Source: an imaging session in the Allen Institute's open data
# A motor cortex neuron that was quieter at work than at rest

A mouse was given water for the activity of one neuron in its motor cortex, and it succeeded on 67 of 68 trials. One might expect that the neuron had been driven hard. Yet it was only a third as active during the task as in a short recording with no task, and on ten trials it earned water without any visible burst.

The neuron did change its timing for a while. After the task was made harder, there were about twenty trials in which its average response rose within a second of the start cue, and then this gain faded. On those trials and others, its response went with that of one neighbour, the same cell that shared its bursts at rest. The session suggests that the task drew on a coupling that already existed, and used only a fraction of the strength the neuron could reach.

## The circuit and the task

Layer 2/3 of motor cortex is a network of excitatory neurons that receive sensory and long-range input, excite one another, and feed the deeper layers that send commands out of cortex. A brain-computer interface makes one of these cells, the conditioned neuron, the sole output that matters. Published work with this task found that the conditioned neuron's response roughly doubles within 40 trials, that most neighbours change little, and that local connectivity changes with learning (Daie and colleagues, 2026, bioRxiv preprint).

Here, 20 hand-picked cells were followed 150 micrometres below the surface of primary motor cortex in a five-month-old female mouse. Her excitatory neurons carried the slow calcium indicator GCaMP6s. Activity is given as the percentage by which a cell's fluorescence exceeded its own baseline, and on this scale a quiet cell reads about 10%. Imaging of this kind misses many isolated spikes (Huang and colleagues, 2021, eLife), so the visible events are probably bursts, and a quiet cell need not be silent.

Each trial began with a water spout withdrawing and a tone sounding, together called the cue. Whenever the conditioned neuron's signal exceeded a threshold, the spout stepped towards the mouse, faster for a larger signal. It had ten seconds to travel six millimetres, after which a lick released water. The next trial waited until the signal had dropped below threshold, and began about two seconds later. Spout speed followed the conditioned neuron closely (rank correlation 0.92, against at most 0.40 for any other cell).

The task lasted twelve minutes. The same cells were also recorded for 116 seconds without trials, ending about two minutes before the task. That period is called rest here, although the mouse may have been moving.

## The neuron's large resting bursts disappeared in the task

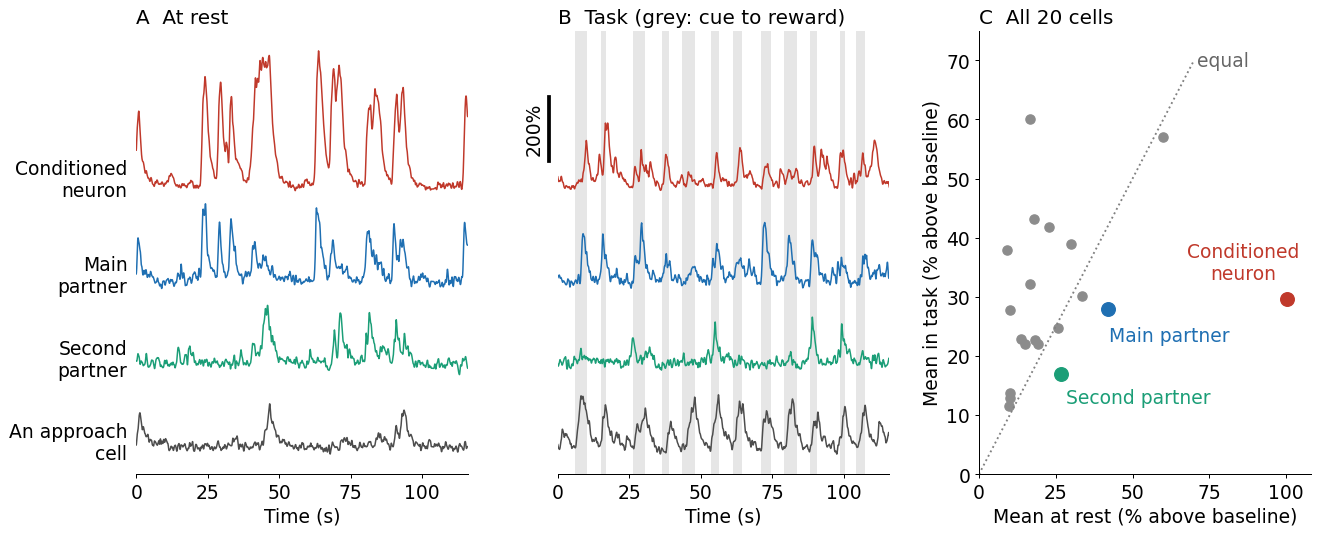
At rest the conditioned neuron produced large bursts, about six a minute, with a median peak 302% above baseline. During the task its bursts came a little less often and were much smaller, with a median peak of 108%. It spent 24% of the rest period more than 200% above baseline, and under 0.2% of the task. Its mean activity fell from 100% to 30%, and no task stretch as long as the rest recording averaged more than 39%. Panel B shows the cell during its best run of trials. In the 44 seconds recorded after the last trial its mean rose to about 60%, but its largest burst reached only about 200%.

Its neighbours as a whole were not quieter. The other 19 cells averaged 21% at rest and 30% in the task, and six were more active in every equally long stretch of the task than at rest. Only two did the reverse, and these were the conditioned neuron's closest companions at rest. Its main partner (correlation 0.74) fell from 42% to 28%, and a second partner (0.58) from 27% to 17%.

The three did not simply go quiet together, however. The partners' bursts were somewhat smaller, but their baselines rose, so that their average brightness fell by only 1% and 4%, against 36% for the conditioned neuron. The next closest companion at rest (0.52) more than tripled its activity in the task.

Loss of focus is an unlikely explanation for the smaller bursts, because the conditioned neuron's baseline was 7% brighter early in the task than at rest, just like the typical cell's. Selection is harder to dismiss. Experimenters choose active cells, and two minutes may have caught this one in an unusual state.

A plausible guess is that the neuron receives an input tied to a posture, movement or state that is common at rest and rare while the mouse attends to a spout. Task-driven inhibition could give the same result.

## Water did not require a burst

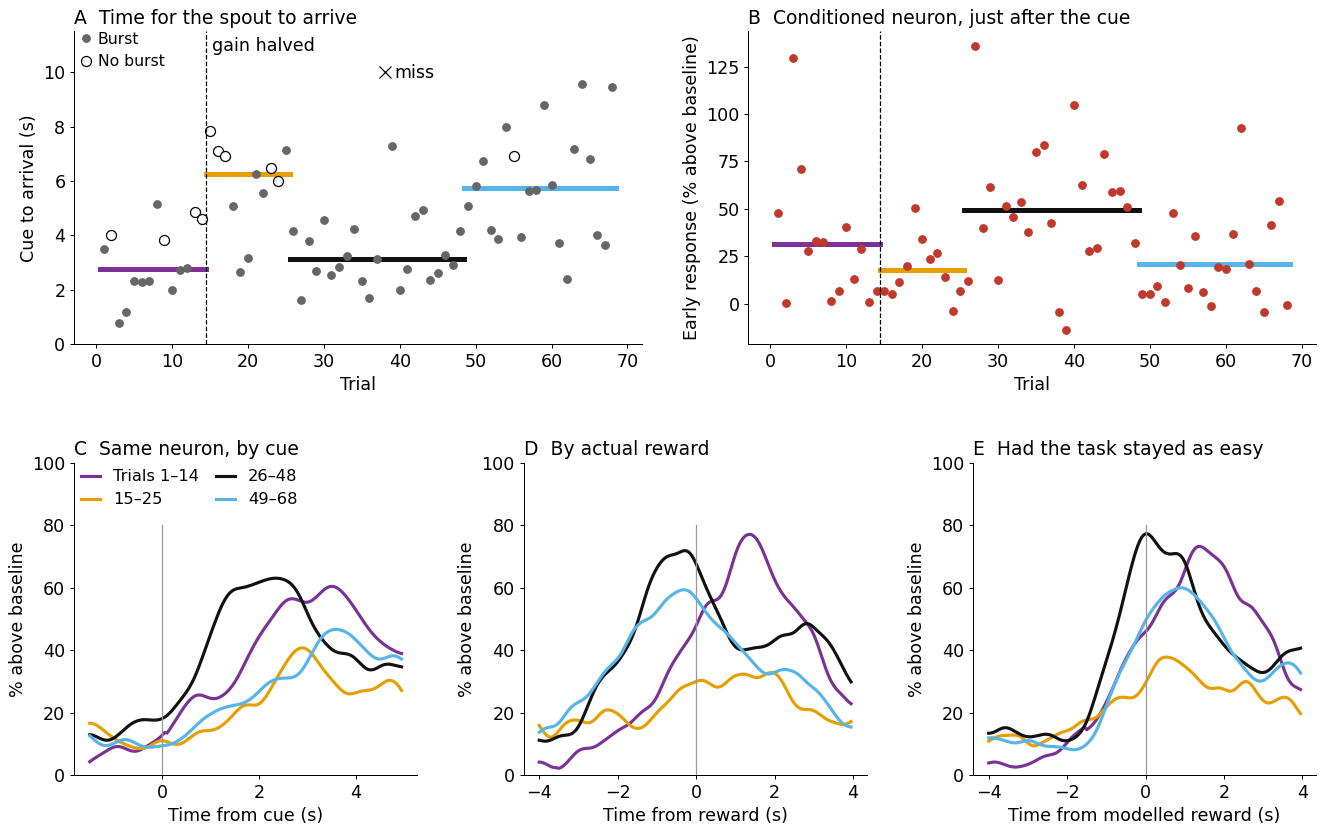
The threshold sat almost exactly at the conditioned neuron's resting baseline. During one stretch of nearly a minute with no bursts, the noisy signal was above threshold 65% of the time, enough to make the spout creep forward. On 11 trials the cell never rose more than 35% above baseline during the approach, and 10 of these were rewarded, nearly all in the first 24 trials (open circles in panel A). In the published protocol the threshold is the median of the resting signal, which for this cell would have been 39% above baseline.

The cell's resting activity would also have done the job. Fed into a model of the spout that matches real arrival times to about a quarter of a second, it succeeds on more than 90% of trials at the harder of the two settings used. With trials starting two seconds after a quiet moment, as in the real task, it takes a median of about 5 seconds. The mouse took 4.4 seconds at that setting.

The near-perfect score is therefore no evidence of control. Bursts bought the mouse a few seconds, and little else. This probably left the circuit with a weak teaching signal, since water followed both activity and its absence.

## When the task got harder, the neuron answered sooner, for a while

From trial 15 the gain was halved, so that the same signal moved the spout about half as fast. The median time from cue to arrival rose from 2.8 seconds in trials 1–14 to 6.3 seconds in trials 15–25. Only part of this was due to the new setting. The conditioned neuron had already gone quiet two trials before the change, and its activity from the opening trials would have brought the spout in about 3.6 seconds even at the lower gain.

About two minutes after the change, the cell recovered. Its early response, the mean activity from 0.3 to 2.3 seconds after the cue, had dropped from 31% in the opening trials to 17% in trials 15–25. It rose to 48% in trials 26–48, though its lead over the opening trials was marginal given the scatter (panel B). Its average response reached half height 0.9 seconds after the cue, compared with roughly two seconds in the other phases (panel C). Arrival time fell to 3.1 seconds, nearly cancelling the harder setting. These phases were drawn after seeing the data, but so strong a run anywhere after the gain change appears in only about 1% of shuffled trial orders.

The improvement did not last. In trials 49–68 the early response fell to 21% and arrival took 5.7 seconds. Roughly two fifths of this slowing came from the cell's baseline dimming by 9%, which put it below the fixed threshold. The remainder reflects a weaker and later response. The mouse still drank briskly, with about 12 licks in the two seconds after the water against 10 in the opening trials, but twice near the end she left the spout waiting for more than five seconds.

Across the whole session the early response had no trend (rank correlation with trial number −0.03). The middle run resembles the rapid learning reported for this task, and the ending may reflect fading motivation. However, a passing spell of greater effort would look the same, and there was no comparison session with the gain left alone.

## The reward came later in the burst as the task got harder

Measured from the reward, the neuron seemed to make a lasting change (panel D above). In the first 14 trials it peaked about 1.4 seconds after the reward, while the mouse was drinking. It averaged 28% just before the spout arrived and 68% during drinking. In trials 26–48 the order was reversed, at 63% before and 40% after, and it stayed reversed in the last phase, at 54% and 35%.

The apparatus can account for most of this shift. With high gain and a bright baseline, the spout arrived at the very start of a burst, whereas later it needed much of the burst to get there. When the last phase's activity drives the model spout at the opening gain and baseline, the opening order returns, at 26% before arrival and 49% after (panel E). Measured from the cue, the cell peaked at about 3.5 seconds in both the first phase and the last. Only the middle run keeps a clear part of the shift, at 44% before and 47% after. The session therefore gives no good evidence that the neuron lastingly moved its burst ahead of the reward.

Late activity had a cost, because the rules made it hold up the next trial. The wait from reward to the next cue was 3.6 seconds after the weakest third of drinking-period responses and 7.8 seconds after the strongest third. The median wait was 9.3 seconds in the opening phase, when a brighter baseline also prolonged it, and 4 to 6 seconds afterwards. As a result the mouse earned 5.0 rewards a minute on the easy setting and 6.1 in her best run on the hard one. The rules thus favoured an early, brief burst over a large, lingering one, although the large resting bursts were missing from the first trials onward.

One trial had little hold on the next. Successive early responses were correlated (0.28), but not once the slow phases were allowed for (0.06). Nor did the cell tire: strong activity after one reward was followed by a slightly larger response to the next cue (0.26, allowing for phase and leftover signal). That is a marginal result among several examined.

## A partner from rest predicted the neuron's good trials

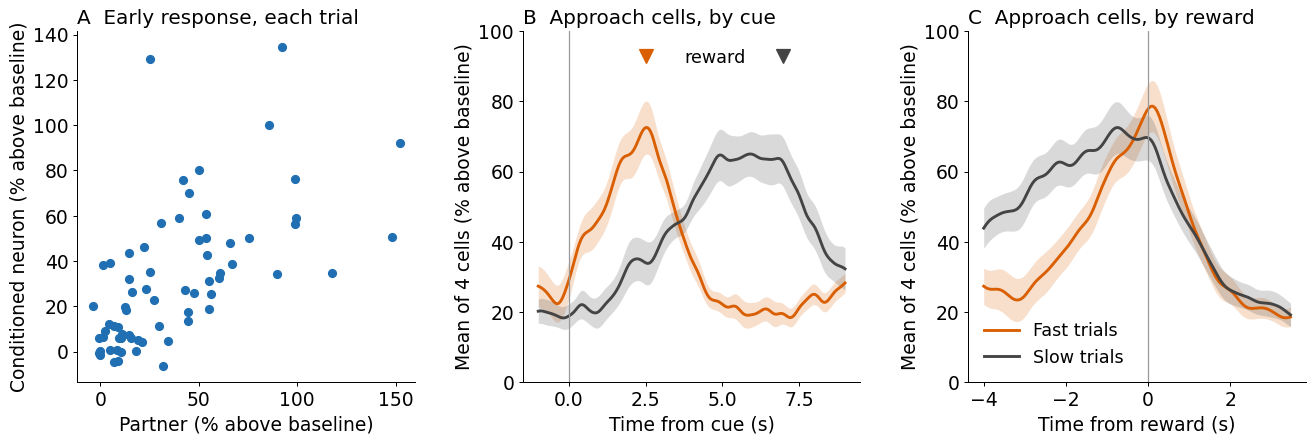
At rest, the conditioned neuron and its main partner were the most strongly correlated of all 190 pairs. Their correlation of 0.74 compares with 0.09 for the average pair, and with at most 0.26 when their traces were slid out of register. Their bursts began together, but the partner peaked first and faded while the conditioned neuron kept climbing. They are not one cell measured twice, since their moment-to-moment noise was unrelated and each sometimes burst alone during the task.

In the task this bond was looser, and their overall correlation fell to 0.27. It remained strong, however, just after the cue. Across trials, the two cells' early responses had a rank correlation of 0.68 (panel A), or 0.56 after allowing for session phase and the signal common to the other cells. The same measure gave 0.37 at random moments and 0.30 just before the spout arrived. On held-out trials the partner alone predicted 34% of the variance in the conditioned neuron's early response. The other 18 cells together predicted none. The partner's own early response rose from 34% to 56% in the good run and fell to 26% afterwards, although it had no control over the spout.

Resting relationships did not all carry over. The second partner said little about the conditioned neuron's early response (0.14). Across all pairs, the pattern of correlations at rest resembled that in the task only moderately (0.33, compared with 0.49 between the two halves of the task).

The likeliest mechanism is an input that the two cells share, perhaps tied to a body movement, or a connection between them. The partner might also sense the spout's movement, but that would not explain their coupling when no trials were running. The partner also tended to lead. Its activity in the first 0.8 seconds predicted the conditioned neuron's later rise (0.53) better than the reverse (0.21). Earlier work, reviewed by Daie and colleagues, found that rapid learning largely preserves existing correlations in motor cortex. This pair fits that picture after the cue, and the wider group fits it only partly.

## Several neighbours stayed active until the water came

Seven of the 20 cells, including the conditioned neuron, rose reliably after the cue, although three of them rose by only 5 to 10 percentage points and one of those had no visible bursts. Nine fell reliably at the reward, and only one rose, slightly. Four of the falls were large, 25 to 49 points, and one of these four approach cells was the main partner. The other five falls were no larger than that in the cell with no visible bursts. Such small changes could come from surrounding tissue or brain movement.

The approach cells followed the progress of the trial (panels B and C above). On fast trials, rewarded at a median of 2.5 seconds, they climbed steeply. On slow trials, rewarded at 7.0 seconds, they climbed later and stayed high. Five seconds after the cue they averaged 63% if the mouse was still waiting and 22% if she had already been served. Both kinds of trial reached a similar peak, and each cell had completed half its fall 0.7 to 1.4 seconds after the reward. With so slow an indicator, that suggests firing stopped at about the time the water arrived. The falls remained 20 to 43 points after allowing for measured brain movement and shared background.

These cells may carry the effort or expectation that lasts until a goal is reached. They could equally reflect whisker contact with the approaching spout, or preparation to lick. The mouse touched the spout before it had fully arrived on 87% of rewarded trials, so these possibilities overlap in time.

## A few neighbours changed within minutes

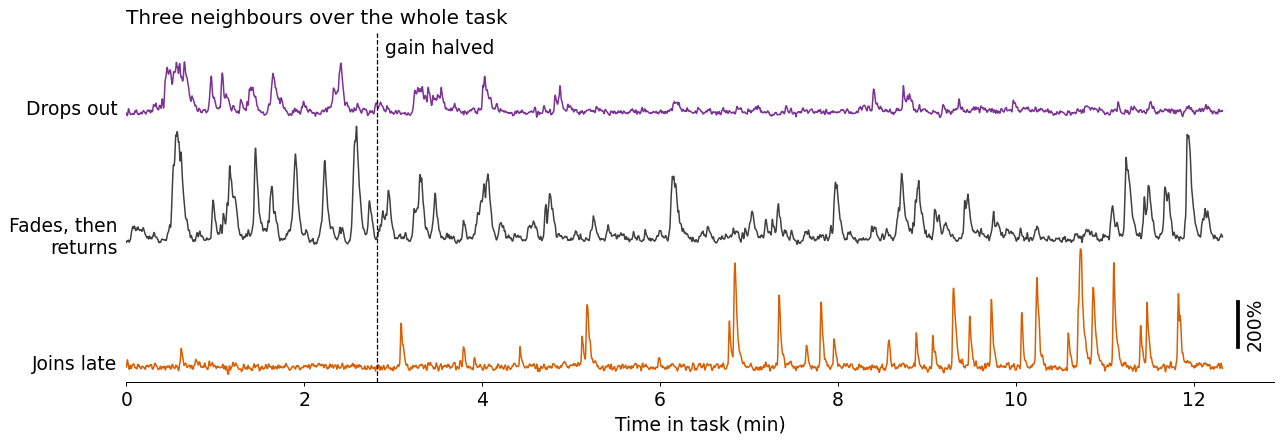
Although the mouse kept succeeding, the cells that accompanied her success did not all stay the same. One neighbour produced eight large bursts in the first 34 trials and one in the last 34. Another produced three and then twenty, and 15 of those twenty peaked within about 1.5 seconds of a reward. A third, one of the approach cells, averaged 135% during the approach in the opening phase and 35% during the good run, then recovered to 65%. These are the most striking cases among the 20. Most cells were steadier, including an approach cell that stayed between 53% and 63% in all four phases.

The cell that dropped out also dimmed by about a fifth, so it may have drifted from focus. Drift is a poor explanation for the other two. One regained bursts of nearly their original size, and the late joiner had already shown large bursts at rest.

Changes within twelve minutes need not mean that synapses were altered. As a guess, the mouse moved through several postures or strategies, each engaging a different few cells, and the easy threshold rewarded all of them.

## What this session shows

In this one mouse, a neuron capable of very large bursts drove a device with small ones. It answered the cue sooner for about twenty trials, briefly compensating for a harder setting, and varied from trial to trial with a partner already evident at rest. Whether this was learning or a change of state cannot be settled from 20 chosen cells without measures of body movement and arousal. The session does show that success rate, total activity and useful timing can come apart.

